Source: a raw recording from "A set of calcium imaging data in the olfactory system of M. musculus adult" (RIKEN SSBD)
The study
In vivo two-photon GCaMP imaging of the adult mouse olfactory system, from sensory neurons to mitral/tufted cells. The collection was made to compare activity during nasal airflow (natural breathing, artificial sniffing or continuous flow) and during odors at several dilutions.

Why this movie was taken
It is one recording of many, not chosen for what it shows. A tracheotomized mouse receives valeraldehyde 1:100 (inferred from the label) for 12 s, with artificial sniffing at one cycle per 0.6 s (inferred). GCaMP3 reports calcium in mitral/tufted cells, probably dendrites in glomeruli; no structure is labeled. Both panels show the same 410 x 24 µm strip. Top: fluorescence, lightly smoothed. Bottom: dF/F against the 48-53 s mean, 4 µm blur: black no change; red +30%, yellow +80%, white +150% or more; blue -25%, cyan -50%. Frames are 0.104 s apart, each the mean of 3 scans, covering 48.0-75.8 s of an 81 s recording. Odor onset was not recorded; about 55 s is inferred from other trials sampled in the series. No motion or bleaching correction; detector offset not subtracted.

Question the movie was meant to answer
Does mitral/tufted calcium change across the strip before, during and after the odor period, and if so where, when and in which direction?

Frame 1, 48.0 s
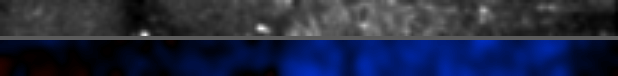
Mitral and tufted cells are the output neurons of the olfactory bulb, and the GCaMP3 signal here probably comes from their dendritic tufts inside glomeruli. Sensory neurons sharing one odorant receptor converge on a glomerulus and release glutamate onto those tufts. Depolarization and spiking then admit calcium, while periglomerular and other interneurons can suppress the same cells. From other work, rhythmic airflow drives sensory neurons even without odor, partly through mechanosensation [PMC7378796], so sniffing alone can drive this circuit. Tracheotomy separates nasal airflow from breathing, letting the experimenter set the sniff rhythm and then add valeraldehyde, an aldehyde that would excite some glomeruli and leave others unchanged or inhibited.

Odor is not expected yet, but the tissue is not uniform. Across the brighter, textured neuropil, calcium signal sits about 10-12% below its own pre-odor mean, while the dimmer, smoother neuropil is within about 5% of its mean. The broad dip has a fairly sharp edge, which suggests one or more glomerular territories sharing input, perhaps caught in a trough of sniff-driven or spontaneous activity. A single frame cannot establish a rhythm, and a slight focus shift could contribute. The dark gap within the dimmer neuropil may be a vessel or a glomerular border.

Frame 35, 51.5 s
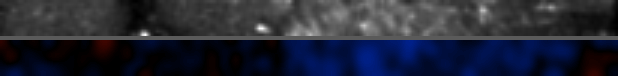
Mitral and tufted dendrites in the textured neuropil cycle with the artificial sniffs. Their calcium swings from about 7-11% below its own mean to 5-10% above it and back roughly every 0.6 s, six crests between 48.0 and 51.5 s, so neither excitation nor suppression is steady. The last moment, 51.5 s, is one of the troughs.

Airflow-sensitive sensory neurons probably deliver a glutamate pulse with each sniff, and calcium then falls as input wanes, inhibition takes hold and GCaMP3 decays. The nearer and farther halves of the textured neuropil rise together, as expected if one airflow pulse reaches both. The dim neuropil next to them carries only a faint ripple of about 3%, and that beyond the dark gap even less, so the drive is territory-specific. Dendritic texture stays in place to within a fraction of a micrometer, so tissue movement is an unlikely cause. No odor response is evident, as expected before the inferred onset near 55 s.

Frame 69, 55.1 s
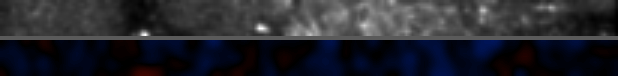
The mitral and tufted dendrites keep to the sniff rhythm and show no sustained odor response yet. In the textured neuropil, calcium crests about 5-9% above its mean and sinks to 4-11% below it on each 0.6 s cycle, up to the last full trough at 54.6 s. Airflow-driven glutamate release from sensory neurons remains the probable source, because the cycle repeats with little change in size.

The dim neuropil departs briefly from its mean: calcium beyond the gap rises about 6% near 53.7 s, and both sides of the gap rise 4-7% at 54.2-54.5 s, then return by 54.7 s. These rises span two territories and end within about a sniff, which fits somewhat stronger single sniffs or spontaneous shared input better than odor. At 55.1 s calcium is within about 2% of its mean everywhere, a shallower dip in the textured neuropil than the troughs before it. If valeraldehyde is arriving around now, its effect has not yet built up in calcium.

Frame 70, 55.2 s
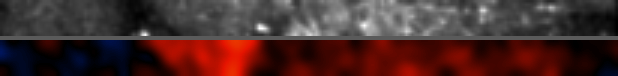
Mitral and tufted dendrites on one side of the dark gap are suddenly excited together, probably by the first sniff carrying valeraldehyde. Within about 0.1 s, calcium in the dim neuropil between the gap and the textured region climbs from near its mean to roughly 20-30% above it, several times its sniff ripple before odor. So fast and synchronous a rise suggests a shared volley of sensory-neuron glutamate, with calcium entering through depolarization and spiking. The response stops at the gap: the dim neuropil beyond stays at its mean. The dim neuropil therefore probably holds two territories with different receptor input.

The textured neuropil also swings from about 2% below its mean to about 10% above it. Its usual upstroke is a candidate cause, but the rise starts about 0.1 s before the established rhythm would have turned upward, so early odor drive or a shifted sniff may contribute. Dendritic texture holds its place, so movement is an unlikely cause. Whether the strong response persists or repeats with later sniffs will test the odor interpretation.

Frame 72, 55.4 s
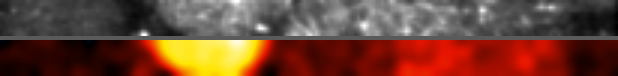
A single glomerulus is probably now strongly driven by valeraldehyde. In the responding neuropil beside the dark gap, mitral/tufted calcium climbs from about 24% above its mean to 62%, then to 90%, and to about 115% at its brightest, within 0.2 s. The larger step comes first, so the rise is already slowing, perhaps as the sniff's glutamate volley wanes or inhibition grows; GCaMP3's own kinetics blur that timing. The active tissue now stands out as a rounded territory about 65 µm wide at half its peak response, a plausible glomerular size. Its edges barely spread while its interior brightens, as expected if dendrites confined to one glomerulus share receptor-specific input.

The textured neuropil is not uniform: its part farther from this glomerulus rises to about 25%, while the nearer part stays near 13%. Before odor the two parts rose and fell equally with each sniff, so the new difference suggests that the farther part is a separate territory receiving some odor drive. Beyond the gap, calcium edges only about 5% above its mean, too little to call a response.

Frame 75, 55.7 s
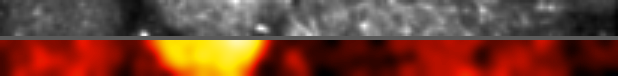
A second territory is now excited, later and more weakly. Beyond the dark gap, mitral/tufted calcium climbs steadily from about 5% to 23% above its mean in 0.3 s, so it too receives odor-related input. Stray light from the strong glomerulus is an unlikely source, because that glomerulus peaks at about 100% near 55.5 s and then falls by a fifth while this rise continues, mostly away from the gap. In other work, onset latencies of odor responses differ by up to about 150 ms between glomeruli but stay tightly aligned within one [PMC6397951]. Here, receptors less sensitive to valeraldehyde, or slower recruitment through the bulb's circuits, could explain the delay.

The textured neuropil also peaks around 55.5 s, then falls to roughly 20% above its mean in its far part and 10% in its nearer part, consistent with a waning sniff. The strong glomerulus is still about 80% above its mean at this ebb, so its calcium outlasts the sniff's peak, through continuing input or slow calcium and GCaMP3 decay.

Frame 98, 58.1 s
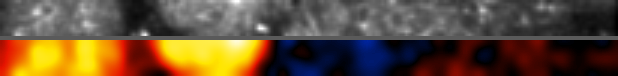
Each sniff now delivers a separate odor pulse, and the two territories flanking the gap take turns. The strong glomerulus crests at about 120-127% above its mean four times between 56.1 and 57.8 s, falling to 82-92% in between. The territory beyond the gap is recruited over about three sniffs: its crests climb from 23% to 58% and then 75% by 56.9 s, and its troughs rise from 19% to 54%, as if successive glutamate volleys summate, helped by slow GCaMP3 decay. It then steadies near 54-70%. It crests as the strong glomerulus reaches its trough, about half a sniff later, which supports separate receptor inputs with different sniff phases.

The textured neuropil keeps cycling on top of a fading odor response. Its far part crests at about 40% near 56.0 s and 28% near 57.7 s; its nearer part goes from 23% to 13%, dipping about 5% below its mean at the 58.1 s trough. Adaptation or lateral inhibition could explain the fading. From the second odor sniff, crests also come about 0.14 s earlier than the pre-odor rhythm predicts, through a re-timed sniff or faster odor transduction.

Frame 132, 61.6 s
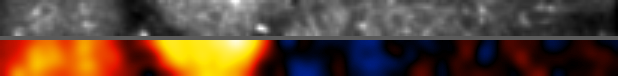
The two odor-excited glomerular territories weaken together while each sniff keeps renewing their drive. Beside the gap, mitral/tufted calcium still swings by about 35-40 percentage points per sniff, but its crests slip from about 115% to 105% above its mean and its troughs from 81% to 70%. Beyond the gap, crests ease from about 61-63% to 55% and troughs from about 50% to 39%, still out of step with the neighbor. Bleaching is an unlikely cause, because the troughs of the nearer textured neuropil stay 3-6% below its mean. Sensory adaptation common to both is plausible: in mouse glomeruli, habituation to prolonged odor reflects reduced sensory input [PMC4585128]. Presynaptic inhibition of sensory terminals or a falling odor supply could add to it.

The nearer textured neuropil crests 12-14% above its mean on every sniff, so it is not suppressed by odor. The far part crests at about 22-26% and never falls below its mean, which shows that it keeps a real odor-related elevation, about 15% averaged over the cycle.

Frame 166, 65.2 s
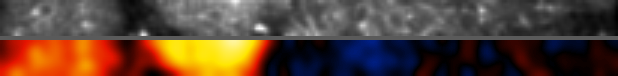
The odor-driven circuit declines slowly while following every sniff. Beside the gap, mitral/tufted calcium crests at about 100% above its mean until 63.8 s and 89-94% after that, with troughs sliding from about 68% to 56%, yet the territory keeps its extent. GCaMP3 decays over hundreds of milliseconds, so this ten-second elevation needs glutamate input renewed on successive sniffs, perhaps with recurrent excitation among the tufts sharing this glomerulus.

Beyond the gap, calcium swings between crests of about 50-57% and troughs of 31-40% with little further loss, and it still crests near its neighbor's trough. Its earlier decline has slowed, as expected if adaptation or presynaptic inhibition is nearing balance with the remaining drive.

The nearer textured neuropil cycles from about 5-7% below its mean to 11-13% above it, with troughs no deeper than before odor. Its far part loses more of its odor elevation, its crests falling from about 23% to 18%. Prolonged activity next door thus produces no visible suppression below the pre-odor range.

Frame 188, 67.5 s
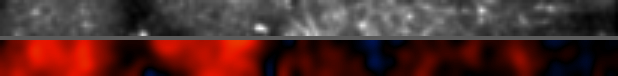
The valeraldehyde drive is ending. The glomerulus beside the gap gives its last full sniff pulses, about 90% above its mean at 65.6, 66.2 and 66.8 s, between troughs of 52-56%. Then it falls without a break, to 62% at 67.0 s, 39% at 67.2 s and 23% at 67.5 s, missing the pulse due near 67.4 s. Beyond the gap, the later-phase territory still crests at about 46% at 67.1 s before dropping to 23% at 67.5 s, as expected if the last odor-laden sniff reaches it second. The timing fits a 12 s odor begun near 55 s.

Loss of sniffing is an unlikely cause. The textured neuropil crests on schedule at 67.2 s, about 15% above its mean, in the very cycle the strong glomerulus misses. Airflow drive therefore persists while odor-specific glutamate input stops, and the smooth fall to less than half in about 0.4 s probably reflects calcium clearance and GCaMP3 decay.

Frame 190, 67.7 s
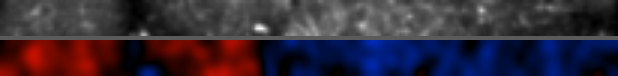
The sniff-driven and odor-driven signals are now falling together but ending at different levels. In the textured neuropil, mitral/tufted calcium drops within 0.2 s from about 5% above its mean to 7-8% below it almost throughout. The depth is no greater than before odor, so an airflow-driven glutamate pulse that wanes, perhaps with inhibition, explains it better than a new post-odor suppression.

The glomerulus beside the gap eases from about 23% to 13% above its mean, and the territory beyond it from 23% to 14%. Both keep residual elevation while their neighbor is at its trough, as expected if odor input has mostly ended and calcium is still being cleared, with GCaMP3 lagging. They now fall side by side, whereas during odor they alternated, which suggests that neither is receiving a fresh pulse. Only the next sniff will show whether odor drive has truly gone. Dendritic texture stays in place, making movement an unlikely cause.

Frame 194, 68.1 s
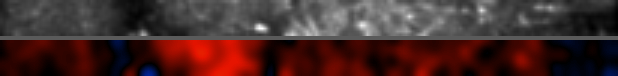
A new sniff re-excites the circuit, and the territories respond in sequence. In the textured neuropil, mitral/tufted calcium jumps from 7-8% below its mean to about 18% above it within 0.2 s, peaks at 67.9 s and has more than halved by 68.1 s. This airflow-driven glutamate release outlasts the odor, and its crest is now larger than any late in the odor period, as if a restraint had been lifted.

The glomerulus beside the gap decays to about 11% by 67.8-67.9 s, then climbs to about 23% at 68.1 s as its neighbor falls. It has resumed after missing one sniff, with a pulse about half as large as those during odor. It trailed the textured neuropil by a similar 0.1-0.2 s throughout the odor, so its timing fits residual valeraldehyde acting through the same input. A late airflow response is less likely, because its small pre-odor ripple ran only about 0.05 s behind.

Beyond the gap, calcium declines to roughly 5%, with no new pulse yet.

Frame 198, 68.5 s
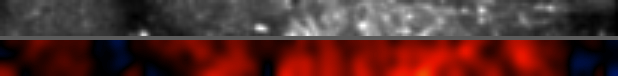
The sniff-driven mitral/tufted territories complete another cycle, while the odor-driven ones stay far below their earlier level. In the textured neuropil, calcium falls through its mean to roughly 5% below it at 68.3 s, then rebounds across nearly the whole territory to about 17-19% above by 68.5 s. The last crest was at 67.9 s and about equal in size, so this fits a steady 0.6 s sniff. The abrupt two-step upstroke suggests a synchronous, airflow-driven glutamate volley; the slower fall, over about 0.4 s, suggests waning input, calcium clearance and GCaMP3 decay.

The glomerulus beside the gap sinks from about 23% to 12-13% and levels off as its neighbor rises. It does not share that upstroke, as expected if its next input arrives later in the sniff. Beyond the gap, calcium reaches about 7-8% during its neighbor's trough and then slips back to 5%: consistent with its later sniff phase but barely above flicker.

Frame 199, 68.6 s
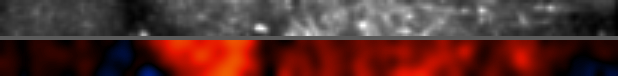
The glomerulus beside the gap fires its own delayed pulse, confirming that its input lags the textured neuropil within each sniff. Its mitral/tufted calcium jumps in about 0.1 s from roughly 13% above its mean to 32%, and about 45% at its brightest. Meanwhile the textured neuropil is already easing, from 17-19% to about 15%. The rise fills the glomerulus and stops sharply at both borders, as expected from a synchronous glutamate volley onto tufts sharing one receptor's input, rather than spillover from its neighbor.

This pulse is larger than the one at 68.1 s, so residual input is not fading smoothly from the end of odor: one sniff brought no pulse, the next a small one, and this a bigger one. Valeraldehyde lingering in the nose or tubing could sustain it, with recovery from odor-evoked adaptation or inhibition enlarging it; a late airflow response is also possible. Beyond the gap, calcium is only about 3% above its mean with no new pulse, so residual drive there is weaker or has yet to arrive.

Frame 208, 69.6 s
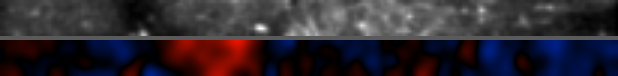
The strongly odor-driven glomerulus beside the gap has settled into a smaller, sniff-locked response. The textured neuropil completes another cycle: its mitral/tufted calcium falls to about 3-4% below its mean by 68.9 s, climbs to 17-20% above it by 69.1 s, and is back slightly below its mean by 69.4 s. The glomerulus follows about 0.1 s later, easing from a 35% crest at 68.7 s to 18% at 69.0 s, cresting again at 32% at 69.2 s, and falling to 14% by 69.5 s. The repeated order supports separate receptor inputs with a latency difference, the same order they kept during odor.

This pulse roughly matches the last, so residual drive is not visibly fading from sniff to sniff. The glomerulus also stays above its pre-odor mean between pulses, which the small airflow ripple seen before odor cannot explain. Lingering valeraldehyde or sensory-neuron after-discharge is more likely, with slow calcium clearance helping. Beyond the gap, calcium sinks to its mean without a visible pulse.

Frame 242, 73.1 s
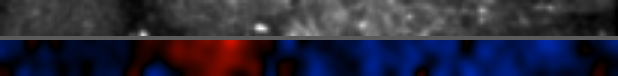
The circuit keeps sniffing, and the residual odor response rides on it. In the textured neuropil, mitral/tufted calcium completes six cycles, with crests in its nearer part easing from about 18% to 13% above its mean and troughs 4-6% below. These crests are about twice those before odor while the troughs are no deeper, so airflow responses look enhanced, perhaps through rebound from odor-evoked inhibition or residual odor.

The glomerulus beside the gap pulses on the same six sniffs, about 0.1 s later each time, cresting at 18-25% with troughs falling from about 11% to 6%. Some six seconds after odor drive fell, this outlasts ordinary GCaMP3 decay, so lingering valeraldehyde or sensory-neuron after-discharge probably sustains it.

Beyond the gap, calcium settles about 3-5% below its mean, and even its faint pre-odor sniff ripple is reduced. The textured troughs show no matching loss, so adaptation or post-odor inhibition explains this better than bleaching, though the deficit is small.

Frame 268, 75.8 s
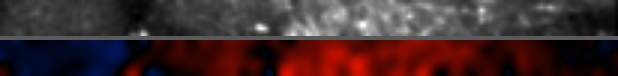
The residual odor drive is expiring while the sniff-driven circuit carries on. In the textured neuropil, mitral/tufted calcium completes four more cycles and is cresting again at 75.8 s; its nearer part crests 13-16% above its mean and sinks 4-6% below it, with no sign of fading. The far part is weaker, cresting at 8-12%.

The glomerulus beside the gap gives a last larger pulse, about 17% above its mean at 73.5 s. Its next three crests reach only 8-9%, still about 0.1 s behind the textured neuropil, and its troughs have come down to its pre-odor mean. Its signal therefore approaches the small sniff ripple it had before odor, as expected when valeraldehyde has cleared and mainly airflow drive remains.

Beyond the gap, calcium stays about 4% low whatever its neighbor's phase, and almost no sniff ripple is visible there. That suggests a slow post-odor depression, from adaptation or inhibition, although slight bleaching could contribute.

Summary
Sensory neurons sharing a receptor converge on a glomerulus, where glutamate excites mitral/tufted tufts and local interneurons restrain them. This strip probably holds at least three glomerular territories. Before odor, the textured neuropil swung about 8% either side of its mean every 0.6 s, a sniff rhythm probably driven by airflow that continues through 75.8 s. At 55.2-55.5 s the glomerulus beside the dark gap rose to about 100% above its mean, then pulsed with every sniff between about 85% and 125%. The territory beyond the gap was recruited over about three sniffs to 75% by 56.9 s, cresting half a sniff out of step with its neighbor. Both then weakened in parallel, to roughly two thirds of their early level. The far textured neuropil also gained a fading odor elevation, from about 25% to 7%. After a last full pulse at 66.8 s the strong glomerulus missed one sniff, fitting the end of a 12 s odor, then gave residual pulses of up to 35% that faded over about seven seconds. The territory beyond the gap settled about 4% below its mean.

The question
Largely answered. Mitral/tufted calcium changes by territory. Beside the gap it increases within 0.3 s of 55.2 s; beyond the gap it increases over about two seconds. Both stay high until about 67 s and are much reduced by 68.5 s. The far textured neuropil shows a smaller increase, and the nearer part a brief one, riding on a rhythm present before, during and after. No odor-driven decrease appears: textured troughs never go deeper than before odor. The small late deficit beyond the gap has no match in the textured troughs, so bleaching alone is unlikely. Three other trials of the same label repeat this pattern. Odor timing is inferred, and no odor-free trial was available, so valeraldehyde specificity is unproven. Unsubtracted detector offset makes percentages hard to compare between territories, and small rises in dim tissue may include out-of-focus light.

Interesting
1. The territories keep a fixed order within each odor sniff: textured neuropil, then the strong glomerulus about 0.12 s later, then the territory beyond the gap about 0.3 s after that. The order holds in all four trials. The strong glomerulus lagged only about 0.05 s before odor but keeps the odor lag afterward, which favors residual odor over airflow. Crests also shift about 0.14 s earlier at odor onset and do not shift back, so the sniff itself may have been re-timed. Test: record nasal pressure with the odor valve, and include blank trials.

2. The strong glomerulus misses exactly one sniff when odor ends and then pulses again, in all four trials. A flush of clean air followed by odor leaving the mucus or tubing could do this, as could brief inhibition. The event is certain, its cause open. Test: measure odor at the nostril, and image sensory terminals alongside the tufts.

3. Airflow crests in the nearer textured neuropil grow from about 7% before odor and 11% late in odor to 15-18% after it, while troughs barely change. The post-odor growth recurs in all four trials. Rebound after lateral inhibition or residual odor could cause it. Test: silence local interneurons and compare with blank trials.

